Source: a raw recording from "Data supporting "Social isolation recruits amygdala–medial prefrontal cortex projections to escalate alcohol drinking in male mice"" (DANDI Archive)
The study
The authors ask how social isolation and the pathway from the basolateral amygdala to the medial prefrontal cortex affect alcohol drinking and neural responses to alcohol and social contact in male mice.

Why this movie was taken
It is one of many miniscope recordings made before or during isolation, and was not chosen for what it shows. Freely moving male Cohort13b-M1-2 is filmed before isolation, in trial 4 of 30, with 15% alcohol and water both offered and no optogenetic stimulation. Prelimbic cortex is imaged one-photon through a GRIN lens; GCaMP7f brightens when a neuron is active. Left: background-filtered fluorescence. Right: each pixel minus its 25th percentile in the clip (a difference, not dF/F), so brightness means a rise above baseline. The clip runs 0 to 59.7 s in 200 frames, about 0.3 s apart, each averaging 3 raw frames. The cue light at 9.8 s signals about a minute of access. Alcohol licks: 2 from 13.1 to 15.0 s, 5 from 53.2 to 53.7 s, 30 from 55.7 to 59.7 s; no water licks. Contrast is fixed; motion and bleaching are uncorrected by the clip makers; scale is not recorded and orientation may be rotated or mirrored. The animal is not visible, and one trial cannot establish a link to behaviour.

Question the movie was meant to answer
Does activity of prelimbic neurons change around the cue and alcohol licking, and if so, in which cells and when?

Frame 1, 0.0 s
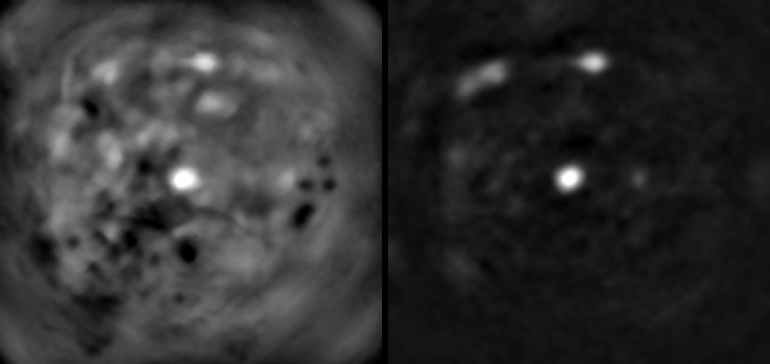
The prelimbic cortex is already active before the trial begins, but sparsely: a few neurons carry raised calcium while most stay near their own baseline. This area, part of the medial prefrontal cortex, is a recurrent network of excitatory pyramidal cells restrained by local interneurons. It receives input from the basolateral amygdala and in other work helps link cues to reward seeking. When a neuron fires, calcium enters through voltage-gated channels and binds GCaMP7f. The signal rises quickly and fades over roughly a second or longer after a burst, so brightness reports recent spiking rather than single spikes.

In the baseline-subtracted view, one compact, soma-like source near the centre is strongest, a second lies near the edge of the lens field, and an elongated patch beyond it is probably two neighbouring cells active together. A faint source flanks the central cell. Another cell, between the two brightest, glows in the filtered view but not after subtraction, so its fluorescence is mostly steady. The dark spots are possibly blood vessels, and one-photon light also blends signal from different depths.

The cue is 9.8 s away and no lick has occurred, so this activity is ongoing. The trial asks whether these or other cells change firing around the cue and alcohol licking.

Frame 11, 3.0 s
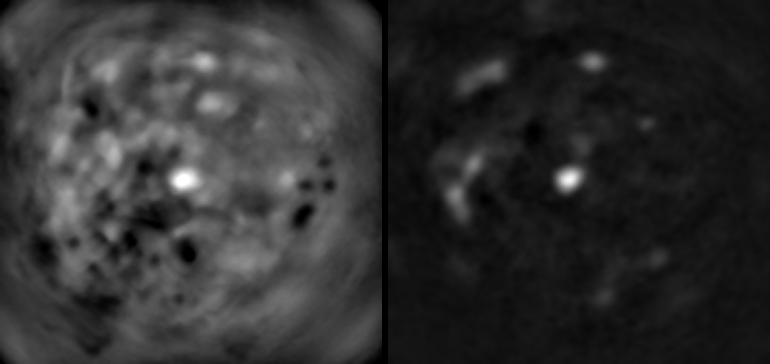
The active set of prelimbic neurons is turning over before any cue: cells that were active at the start are quieting while others begin to fire. The edge cell dims steadily, the elongated pair more modestly, and the central cell stays strongest but starts to fade late in the interval. Calcium is probably being pumped out and released from GCaMP7f faster than new spikes replenish it. The decline over three seconds is slow for the sensor alone, so some firing may continue. Bleaching fits poorly, because other cells brighten meanwhile.

The clearest recruitment is on the elongated pair's side of the field. A diffuse glow appears there first, possibly out-of-focus cells or neuropil, then two adjoining sources emerge by 2.4 s and strengthen by 3.0 s. They are probably neighbouring neurons sharing input, though one-photon blur could merge their signals. Across the field, a small source appears by 0.9 s and weakens as faint ones emerge elsewhere. With no cue or lick yet, this shifting is the background that later responses must exceed.

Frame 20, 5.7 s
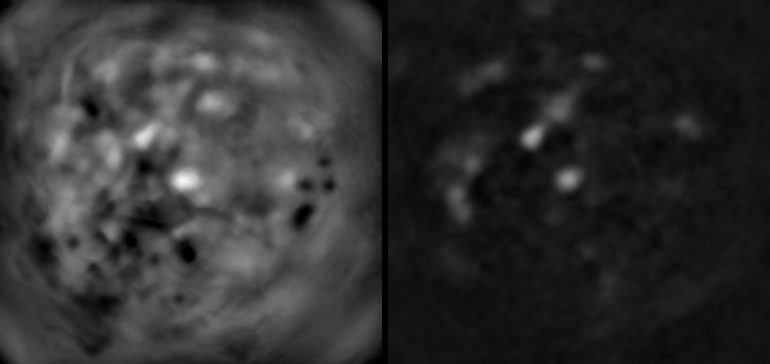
A new group of prelimbic neurons has started firing abruptly, while the cells that were active earlier keep quieting. Between the central cell and the elongated pair, a compact source is absent at 4.8 s, clear by 5.4 s and rivals the central cell at 5.7 s. This fast rise fits a spike burst driving calcium in faster than it can be cleared. Its site was slightly below baseline until about 4.2 s, so the cell was probably near silent, though background filtering could also create that dip.

A broader, dimmer patch beside it rises in the same period, as does a faint source across the field. The patch may be an out-of-focus neuron or neuropil; shared input could explain the near-coincidence, but one event cannot show it.

The central, edge and elongated sources fade gradually, and the two adjoining neurons recruited earlier now decline too. The cue is still about 4 s away, so abrupt, clustered onsets occur without it.

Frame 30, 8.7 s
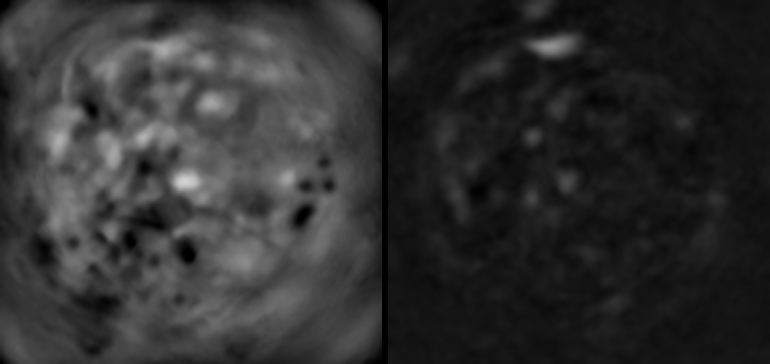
The earlier group of prelimbic neurons is falling silent together while a different source, at the lens margin, begins firing strongly. The cell that burst at 5.7 s holds near its peak until about 6.3 s, then fades smoothly to a faint remnant by 8.7 s. The central cell, the broad patch and the adjoining neurons recruited earlier also fade. Spiking has probably tapered off, letting calcium extrusion win. Reduced shared excitation or local inhibition could explain the common decline, but the movie cannot separate them.

The margin source is faint at 7.8 s, grows by 8.1 s and dominates by 8.7 s. This build-up suggests sustained or accelerating firing. Its stretched outline probably reflects GRIN lens distortion or several merged cells. Tissue motion seems unlikely to explain it, since the central cell stays in place. A small, faint source also appears beside the central cell at 8.7 s.

The margin source's rise starts about 2 s before the cue, so the cue cannot have triggered it.

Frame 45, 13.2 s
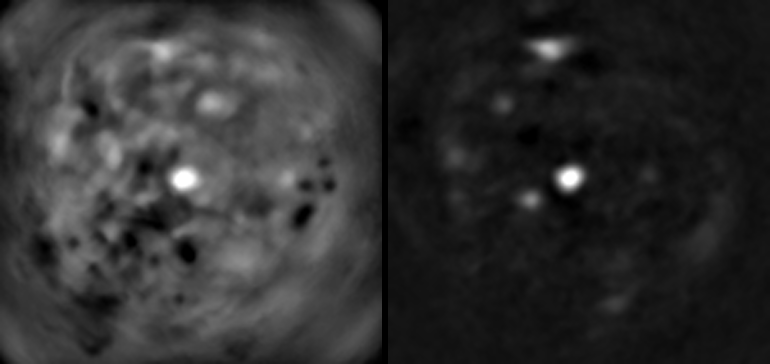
The central prelimbic neuron, nearly silent when the cue light comes on, starts firing strongly in the gap between cue and first lick. It stays near baseline until 11.1 s, rises from 11.4 s, is the brightest cell by 12.6 s and exceeds the display range by about 13 s, which hides its true peak. Such a build-up suggests repeated spiking that loads calcium faster than it clears. Since the rise precedes the lick at 13.1 s by over a second, licking or alcohol taste cannot have started it. It could reflect a delayed cue response, approach or expectation (in rats, medial prefrontal populations encode the intent to drink alcohol, PMC6712204), but this cell was also active at 0 s without a cue, so chance remains possible.

The neighbour that appeared at 8.7 s and another neuron, toward the margin source, both start before the cue, so the cue did not recruit them. The neighbour keeps climbing through the cue to a strong peak near 11.1 s, while the other levels off by about 10.2 s. Both decline as the central cell climbs, so the prelimbic cells are not responding as one. The margin source stays active throughout, easing after about 11.4 s.

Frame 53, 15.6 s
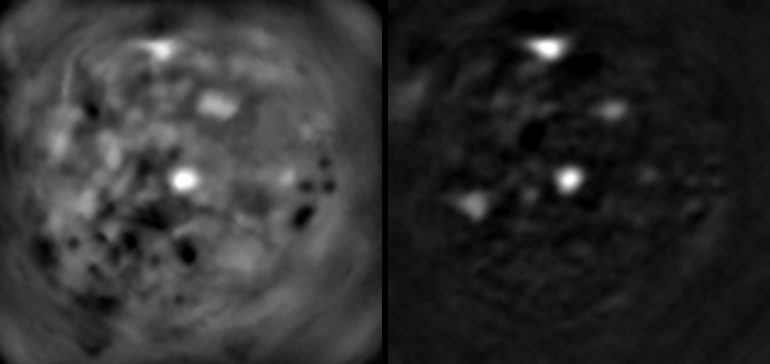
Three prelimbic sources begin firing between the two isolated alcohol licks, while the central neuron passes its peak. One lies beyond the central cell's neighbour, one is within a patch whose fluorescence was previously mostly steady, and the third, elongated, lies at the lens edge. The first two start at about 14.7 s and are clear by 15.0 to 15.3 s, suggesting that spiking begins to outpace calcium clearance about 1.5 s after the first lick and just before the second, at 15.0 s. The lens-edge source builds more slowly. Their near-coincidence suggests shared input; taste, approach or chance could each explain the lag.

The margin source, already active before the cue, strengthens from about 14.4 s, probably through renewed firing. The central cell stays very bright until about 14.7 s, then eases slightly, while its neighbour and the neuron toward the margin source fade. Cells therefore keep rising and falling separately through the licks. Fine ripples from 14.7 s suggest slight tissue motion, so the faintest changes are uncertain, but the new sources keep growing, as activity would.

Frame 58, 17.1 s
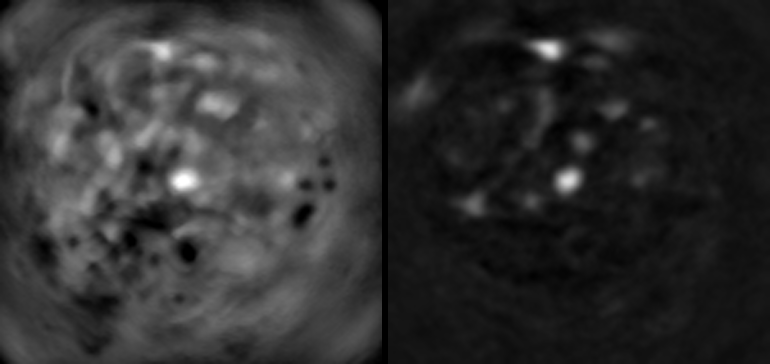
Prelimbic activity passes to other neurons after the second alcohol lick, while the central cell and the two cells recruited first between licks start to quiet. Next to the central cell, on the side facing the margin source, a compact source is absent at 15.9 s, faint at 16.2 s and peaks near 16.5 s, fitting a brief spike burst; it already eases by 17.1 s. This onset, about 1.2 s after the lick, could reflect taste or ingestion, but the same site also lit up at 3.0 s, before any cue or lick.

From 16.8 s, two cells seen earlier begin to fire again: the edge cell from the start of the trial and the compact cell that burst at 5.4 s. Both sites had been below baseline, so the dark spots there vanish because those cells fill with calcium. A separate glow near the margin source rises in step, and a faint curved band reaches toward the compact cell; the band could be neuropil or a process, with a focus shift less likely because other structures stay in place.

The elongated lens-edge source strengthens until about 16.2 s and persists, so the decline is not shared. The margin source eases slightly.

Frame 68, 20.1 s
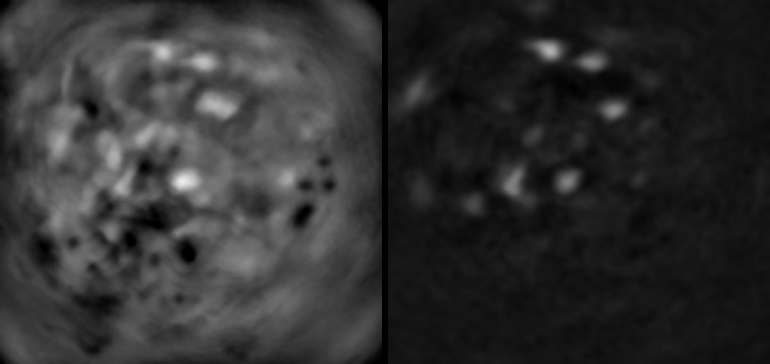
Prelimbic neurons start firing in two clusters of onsets, about 2 s and 5 s after the last lick, while the cells active during the licks fade. The first cluster continues from the previous interval: the edge cell and the compact cell that burst at 5.4 s both climb to peaks near 17.4 to 17.7 s, and the glow near the margin source and small sources far from it brighten at about the same time. As the curved band fades by about 18.6 s, the compact cell at its end remains active and brightens a second time near 18.9 s.

Between 19.5 and 20.4 s, a forked source brightens from near baseline beside the central cell's neighbour, the patch neuron recruited between licks fires again, and the edge cell begins another bout. Shared excitation or released inhibition could synchronise these cells, but a few coincidences could be chance. Tissue motion is less likely, since the central cell stays put and keeps dimming. The fork may be overlapping cells or a soma with a process.

The central and margin sources fade gradually, probably with some residual firing. No lick can have immediately triggered the 20 s onsets.

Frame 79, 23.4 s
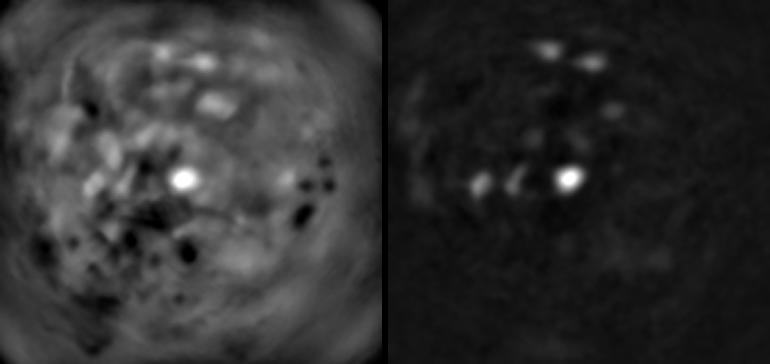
The central prelimbic neuron starts another strong firing bout more than 6 s after the last alcohol lick, with no lick near it. Its calcium decays until 21.3 s, then rises from 21.6 s and is at the top of the display range by 23.4 s, so repeated spiking probably outpaces clearance. As this cell was also active at 0 s and before the first lick, its bouts need neither cue nor licking as an immediate trigger, though approach or expectation during access remains possible.

The cell beside it that burst at 16.5 s rises at the same time but peaks near 22.2 s and fades. They may briefly share input, but their firing soon diverges.

Beyond the fork, a source emerges by 21.3 s, weakens, then returns more compactly at 23.4 s at the same site, fitting two short bursts. The fork, patch neuron and margin source decay, as does the edge cell after peaking near 20.7 s, so the near-synchronous firing at 20.1 s was brief.

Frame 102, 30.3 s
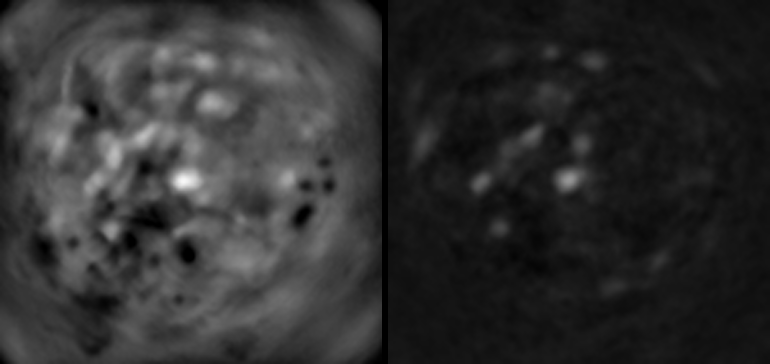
The prelimbic neurons keep handing activity from one small group to another, although no lick has occurred since 15.0 s. The central cell stays at the top of the display range from about 23.4 to 26 s and then dims through 30.3 s. That is slow for GCaMP7f alone, so its firing probably tapers rather than stops. The edge cell fires a third abrupt bout, nearly doubling its signal between 24.0 and 24.6 s, as a compact source across the field, faintly active near 1 s, brightens by 25.8 s and fades. Cells are thus being re-used, not simply replaced.

As the fork fades, a broad glow develops beside it by 25.8 s, possibly out-of-focus cells or neuropil. The neuron beyond the fork brightens again at 27.0 s, fitting renewed spiking. By 27.9 s, the central cell's neighbour that burst at 16.5 s fires again with a small source among the dark spots. The neighbour's rise while the central cell declines strengthens the case that any shared drive is intermittent. By 30.3 s most sources are weak, though the compact cell that burst at 5.4 s is just emerging again near the fading glow, its outline elongated. Such turnover needs no immediate lick, but unseen behaviour could contribute.

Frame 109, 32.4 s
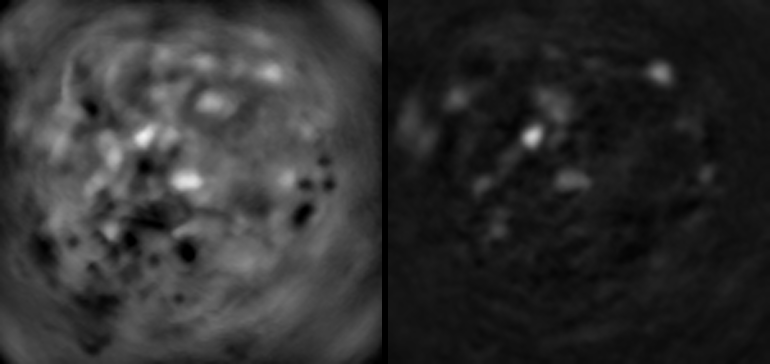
The prelimbic network re-activates a set of neurons that includes two seen before the cue, more than 15 s after the last lick. The cell that burst at 5.4 s, just emerging at 30.3 s, becomes compact and the brightest by 30.9 s, as a rapid spike burst would do. It peaks around 31.2 s and dips only slightly by 32.4 s, so it probably keeps firing. The broad glow beside it rises with it, at or close to the patch that accompanied it at 5.4 s, so the two probably share input; the glow may be an out-of-focus cell or neuropil.

The central cell keeps dimming, but its signal widens to one side by 31.2 s. An adjoining neuron has probably started firing there, since nearby sources do not shift with it. The neighbour that fired again at 27.9 s fades almost completely.

A neuron near the lens edge is absent at 31.2 s, clear by 31.8 s and sustained, while another far across the field builds more gradually from 30.6 s. Their different onsets argue against one synchronous volley, and neither cue nor lick immediately precedes them.

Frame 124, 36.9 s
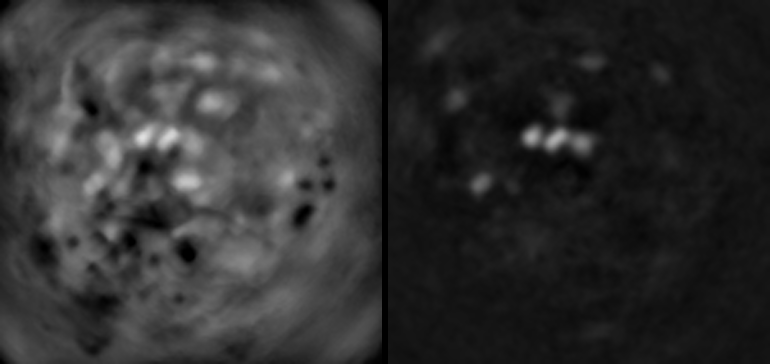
Neighbouring prelimbic neurons join in sequence into a tight active cluster, about 18 to 22 s after the last lick. Beside the compact cell that fired from 30.9 s, a second is barely detectable at 33.0 s but very bright by 33.9 s, fitting a rapid spike burst. The first has dimmed by then but recovers by 34.8 s, so renewed spiking is likely. Both stay bright to 36.0 s, too long for a single burst's decay, then ease slightly as a third cell lights up next to them by 36.6 s. The third is the central cell's neighbour that burst at 16.5 and 27.9 s, so the cluster gathers neurons that have already fired in other company. Local excitation or shared input could recruit adjacent cells, but their staggered onsets argue against one common volley.

The broad glow narrows toward the second cell as that cell fires, so some of it could be a dendrite, though an out-of-focus cell remains possible. The central cell falls nearly to baseline by 34.8 s, and the lens-edge neuron fades gradually. Between 36.0 and 36.6 s the neuron beyond the fork, which had been decaying, fires again, and the edge cell and fork brighten weakly, so recruitment is not confined to the cluster.

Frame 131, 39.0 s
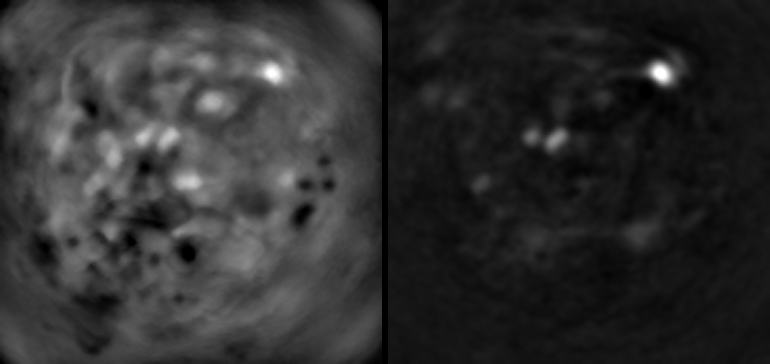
The lens-edge neuron that fired at 31.8 s starts a second, stronger bout and becomes the brightest source while the tight cluster quiets. It is only faintly active until 37.5 s, begins to rise by 37.8 s, is strong by 38.4 s and reaches the top of the display range by 39.0 s. A build-up of over a second suggests repeated spiking that loads calcium faster than it clears. An arc beside it brightens from 37.8 s and weakens by 39.0 s, perhaps an adjoining cell or process with its own brief activity, though lens distortion could contribute.

The cluster does not shut off together. Its third cell fades almost completely in about 2 s, as after a short burst with little further spiking. The first two dim more slowly, and the second stays brighter, so they probably keep firing at a lower rate.

By 39.0 s a diffuse source and a thin band appear across the field, possibly out-of-focus cells and neuropil; faint ripples leave slight tissue movement possible. The nearest licks are over 14 s away, so none immediately triggers this handover.

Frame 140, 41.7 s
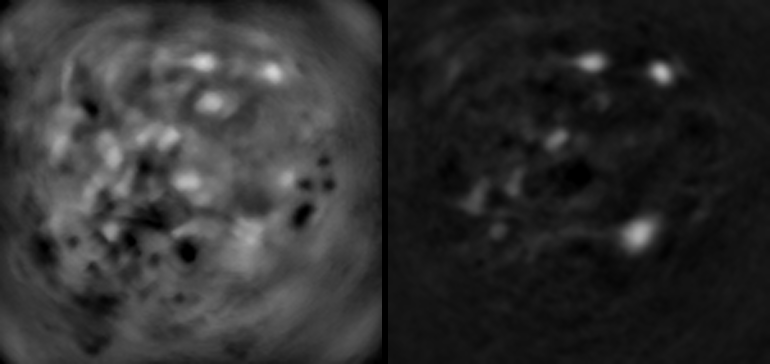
Two prelimbic sources become strongly active as the lens-edge neuron's bout winds down, one of them a cell seen since the start. The diffuse source across the field strengthens almost continuously until about 40.8 s, then holds until near 42 s, fitting sustained firing. Its blurred outline suggests an out-of-focus cell or overlapping cells. The thin band leading to it stays faint and intermittent, so it could be a process or neuropil.

The edge cell, active at 0 s and in several later bouts, is barely detectable at 39.6 s and strong by 40.8 s, fitting a spike burst. The lens-edge neuron is already dimming by then, so the two do not fire in step. In the cluster, the first cell fades almost completely while the second still glows, and the third brightens weakly near 40.2 s and fades.

The central cell is now at its lowest level, below baseline by 40.2 s. Baseline here is each site's 25th percentile, so an often-active cell falls below it whenever it rests; this means little firing rather than demonstrated inhibition. The fork, the source first seen between licks and the small source among the dark spots brighten weakly again by 40.8 to 41.7 s. No lick has yet resumed.

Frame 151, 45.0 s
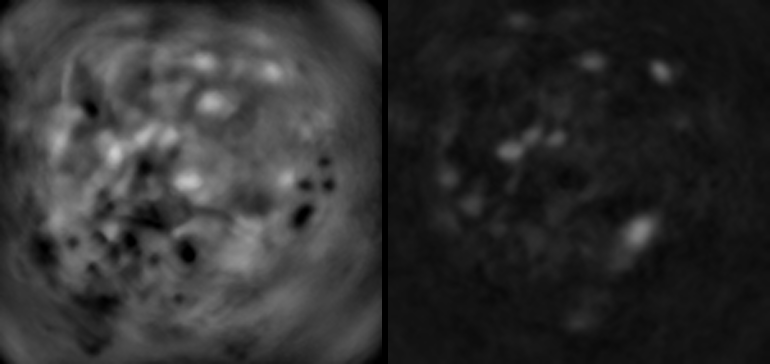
The prelimbic network hands activity to a neuron near what remains of the cluster while the strongest recent cells wind down. This neuron, at the site of the broad glow seen beside the fork at 25.8 s, is undetectable at 42.3 s, clear by 42.9 s and near its peak from 43.2 to 43.8 s, then eases, fitting a short spike burst followed by calcium clearance. The glow therefore probably included this cell's own earlier firing. Between it and the cluster's still-glowing second cell lies the cluster's first cell, which fades to near baseline by 43.8 s and abruptly fires again at 45.0 s. Adjacent cells thus again fire in staggered order.

The lens-edge cell, the edge cell and the diffuse source dim gradually over about 3 s, suggesting tapering firing. The diffuse source also elongates by 45.0 s, perhaps exposing an overlapping cell or process. Weaker sources appear near opposite lens margins at different times.

The source first seen between licks peaks near 42.3 s and fades in place, and the resting central cell's dip shallows slightly. A common tissue shift would not produce these separate time courses, so local activity fits better. The next lick is still over 8 s away.

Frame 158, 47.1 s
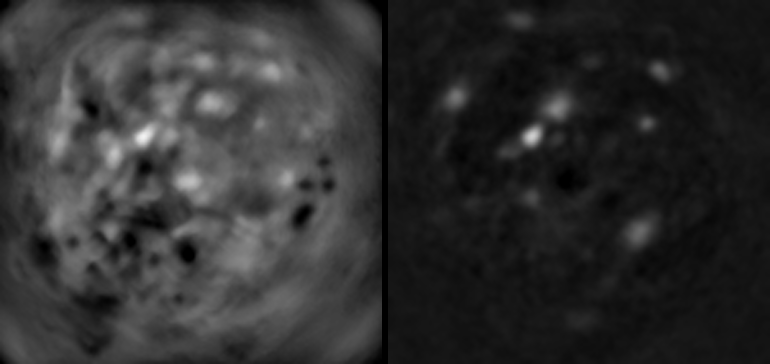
The cluster's first cell now fires a strong bout, and prelimbic neurons around it and farther away join within about a second. It is only modestly active at 45.0 s, climbs steeply by 45.6 s, peaks near 46.2 s and eases slightly by 47.1 s, fitting a spike burst followed by reduced firing. Its flanking neighbours keep dimming, so it is not simply glow spreading from them.

The broader patch beside it brightens from 45.0 s, as it did when this cell fired at 5.4 and 30.3 s, so the two may belong to a loose ensemble with common input. The source near the lens margin that built up from 30.6 s also rises again, from 45.6 s. Yet the compact cell fired near 17 s without a clear rise of either partner, so the coupling is partial. A small distant cell, active near 17 to 19 s, brightens by 45.6 s too. Different time courses suggest each cell's own inputs also matter.

The central cell stays at its resting level, slightly below the percentile baseline. The next lick is about 6 s away, so licking cannot have triggered this recruitment.

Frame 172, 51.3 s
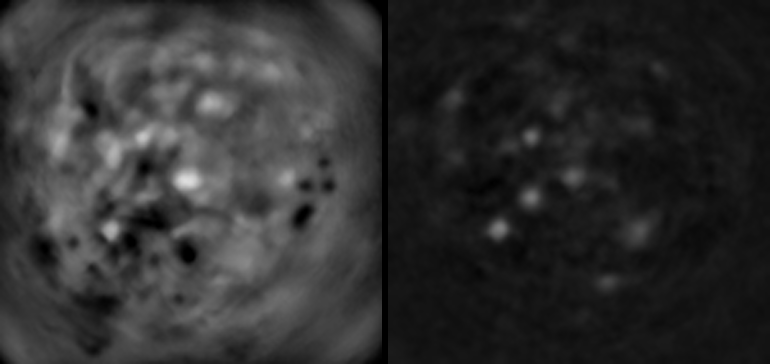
The prelimbic network passes activity from the cluster to three neurons that fire in turn, starting before alcohol licking resumes; all three have fired before. The first, the central cell's neighbour that was active around the cue, is faint by 46.8 s, climbs to a peak near 48.6 s and then fades slowly, so it probably keeps firing at a lower rate. The second is the central cell: it stays at its resting level through 49.5 s, rises from about 49.8 s and peaks near 50.4 to 50.7 s. This is its third clear onset in the trial, weaker than those at 11.4 and 21.6 s, with no cue or lick beside it. The third, among the dark spots, was weakly active earlier; it is barely detectable at 50.7 s and bright by 51.3 s, fitting a spike burst.

Meanwhile, the first cluster cell, its patch and the distant cells dim together, suggesting less shared excitation or more inhibition. The cluster's third cell, beside the central cell, rises briefly near 48.6 to 49.2 s and fades, blurred as if partly out of focus. The last onset precedes the next lick by about 2 s; approach could contribute, but similar onsets occurred far from licks.

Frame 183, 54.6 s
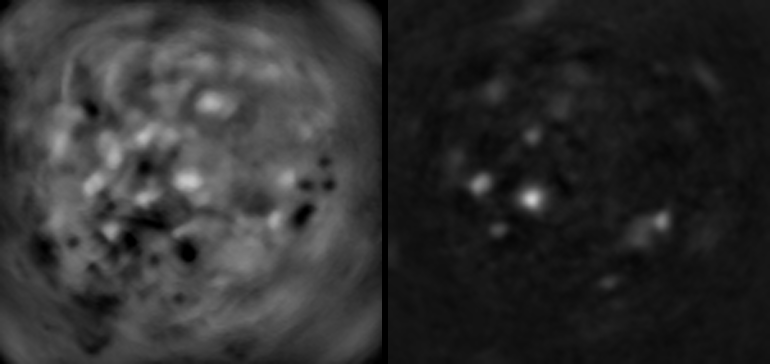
Three prelimbic neurons become more active around the five-lick alcohol bout (53.2 to 53.7 s), but one near them fires earlier. That earlier cell, the cluster's first, flares again by 52.2 to 52.5 s, then fades, so licking cannot have triggered it.

Next, a compact source beside the fading diffuse one starts at about 53.1 s, is clear at 53.4 s and peaks near 54.0 s. It has shown no comparable earlier bout, and it starts so close to lick onset that approach, the licking movement or first taste could each contribute. From 53.7 s, the central cell's neighbour reverses its decline and becomes the brightest by 54.6 s, and the neuron beyond the fork fires from the same time. Both still climb after licking stops, as continued spiking and slow calcium build-up would produce. Taste or ingestion is possible, but both had strong bouts far from licks, the neighbour near 11 and 48 s and the other near 24, 27 and 36 s.

The central cell returns to about baseline by 54.0 s and the dark-spot cell dims, so this is selective recruitment, not a network-wide rise. The next bout, at 55.7 s, offers a test of whether the same cells respond.

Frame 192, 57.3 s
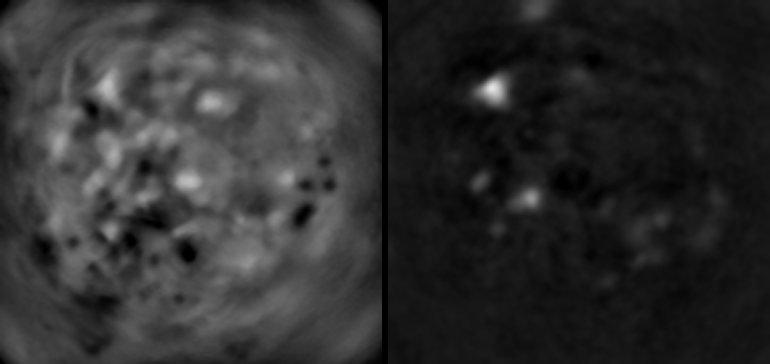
A different prelimbic neuron dominates the new licking bout, while the cells active around the five-lick bout quiet instead of responding again. This neuron, toward the lens edge, had no clear earlier bout of its own. It begins to rise at about 54.3 s and is brighter by 55.2 s, before licking resumes at 55.7 s, then keeps climbing steadily through 57.3 s, fitting repeated spiking that outpaces calcium clearance. The new licks cannot have started its rise, and no sharp acceleration marks their onset; approach or aftereffects of the earlier licks are possible. By 57.0 s its signal starts to extend toward the centre, onto the site of a neuron that was active at 9 to 10 s, so a second cell is probably joining. A source at the lens margin strengthens too, beginning before the bout.

The compact cell that peaked near 54.0 s fades, and the central cell's neighbour dims. That neighbour's signal gains a side extension from 56.4 s, possibly an adjoining cell or process. The central cell rests below baseline again, probably firing less. Brief ripples at 55.8 s suggest slight motion, but the dominant cell's sustained growth outlasts them. Two bouts are too few to establish lick selectivity.

